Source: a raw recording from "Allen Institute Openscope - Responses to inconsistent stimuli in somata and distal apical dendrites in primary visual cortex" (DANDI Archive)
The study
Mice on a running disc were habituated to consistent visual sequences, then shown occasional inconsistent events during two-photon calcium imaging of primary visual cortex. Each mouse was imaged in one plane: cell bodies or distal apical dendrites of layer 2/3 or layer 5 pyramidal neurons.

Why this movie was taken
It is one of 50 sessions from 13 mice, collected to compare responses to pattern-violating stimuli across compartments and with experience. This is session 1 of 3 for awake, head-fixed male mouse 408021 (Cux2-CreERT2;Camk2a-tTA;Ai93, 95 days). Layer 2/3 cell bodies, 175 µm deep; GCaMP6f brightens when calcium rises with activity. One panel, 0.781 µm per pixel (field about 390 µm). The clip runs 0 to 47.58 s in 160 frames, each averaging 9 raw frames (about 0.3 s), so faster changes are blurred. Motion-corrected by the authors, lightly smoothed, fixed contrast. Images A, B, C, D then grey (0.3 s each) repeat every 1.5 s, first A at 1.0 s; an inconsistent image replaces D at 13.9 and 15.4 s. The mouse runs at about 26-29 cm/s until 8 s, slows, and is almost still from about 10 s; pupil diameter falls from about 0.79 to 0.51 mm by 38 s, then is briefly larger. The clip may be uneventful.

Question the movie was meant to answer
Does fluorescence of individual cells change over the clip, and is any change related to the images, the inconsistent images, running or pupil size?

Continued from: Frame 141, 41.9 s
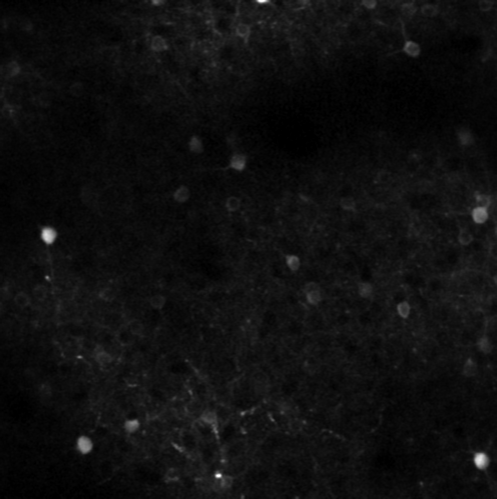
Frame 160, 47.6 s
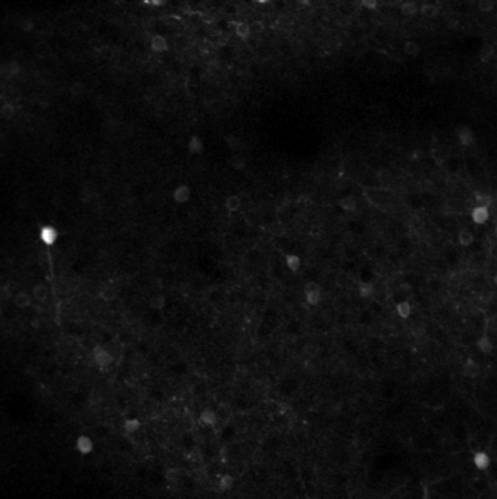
Layer 2/3 goes quiet briefly, then fires in two further clusters and a last single-cell burst. By 42.8 s the cells beside the dark band and in the upper right have dimmed, and the lower-edge arbor has largely faded by 43.7 s. It relights at 44.0 s. At 44.3 s, in grey, the trio's lowest cell bursts into its dendrites and the lower-left tangle lights across it. Hot spots surround a blurred soma at the uppermost cell's position, lasting to about 44.9 s and probably marking an overlapping out-of-plane neuron.

At 45.5 s, during D, the arched branches and the process beside the central ring light together again, and by 45.8 s further winding dendrites join for about 100 µm. At 47.0 s, also during D, the left-edge neuron bursts into its dendrite, which is fading as the clip ends.

Overall, most large bursts follow no single image, but a few cells keep a consistent A-B timing while missing many cycles. Orientation, which varies between repeats, could decide which cycles succeed. The second inconsistent image drew a broad but weak response and the first did not, so any surprise signal remains a two-trial hint. Activity is lowest at 17-24 s, as the pupil narrows, but one such episode cannot establish a link.

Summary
Layer 2/3 pyramidal neurons of mouse V1 combine visual, recurrent and feedback input. When they spike, calcium entering the soma and dendrites brightens GCaMP6f. Here activity is sparse and keeps passing between cells. During running, individual neurons burst in turn, such as the left-edge cell at 6.9 s and a right-edge cell at 7.8 s, often lighting about 100 µm of dendrite, probably through back-propagating spikes. Dendrites usually dim before somata, as expected if thin branches clear calcium faster. Bursting continues after the mouse slows (10.2-12.0 s). The first inconsistent image (14.1 s) evokes no surge; under the second, many cells and branches brighten weakly within one frame (15.6 s). After a lull (17.4-19.8 s), several neurons fire almost together at 20.0-20.3 s and mostly dim within 0.3 s. Further clusters follow at 26.0, 27.8, 29.9, 38.0, 39.2 and 44.3 s, with overlapping but changing membership, suggesting intermittent shared drive. The 39.2 s cluster coincides with a brief backward movement and a widening pupil. Many rings barely change throughout.

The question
The movie answers this partly. Cell fluorescence clearly changes: the left-edge dendrite is lit at 9.3 s, nearly dark at 31.7 s and lit again at 47.0 s, while neighbouring rings hold steady, so focus shift is an unlikely cause. Most large bursts have no fixed image, but a few cells are timed by the sequence. The lower-left trio's middle cell bursts around A-B in most cycles to 16.5 s, is silent for about 20 s, then returns at that phase (37.4, 38.9, 40.4 s). A cell bordering the dark band and its upper-right partner rise together during B at eight times from 1.5 to 41.9 s. Such locking appears at the 1.5 s period, is much weaker or absent at other periods, and was not found in a session of the same mouse without the sequence. Each cell misses many cycles. Mean orientation varies between repeats, and most V1 neurons are orientation-selective [PMC5039332], so tuning could explain this. One upper-left arbor responds under both inconsistent images but also at 9.6 and, weakly, 20.0 s under normal D. These images also change position and orientation, so two trials cannot isolate surprise. Running is not required. New events are about as frequent just after stopping (10-17 s) as during running, fall to about a quarter at 17-24 s as the pupil narrows, and partly recover; one transition cannot assign the cause.

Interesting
1. The upper-right soma above the bright right-edge cell bursts at 6-16 s, last at 15.6 s, then dims over several seconds and never recovers. Its firing could decline after running or with falling arousal, or its input orientations may not recur. Confidence is high for the dimming, low for the cause; steady neighbours make an axial shift unlikely. Test across many running bouts, sorting cycles by orientation.

2. Multi-cell clusters follow a lull in the still mouse. They could be slow cortical fluctuations, or abnormal events, seen in one of seven mice of this genotype but typically absent from visual cortex and covering large regions [PMC5604087]. Few cells join here, which argues against them. Confidence is moderate for clustering, low for mechanism. Compare with shuffled onsets at full frame rate, and record local field potential with imaging.

3. Some hot spots outlast their branches (21.2, 40.1 s). They could reflect local dendritic calcium entry, or simply more volume in the plane. Confidence is moderate for persistence, low for local events. Test with fast volumetric imaging of soma and dendrites in sparsely labelled cells, then block NMDA receptors locally.

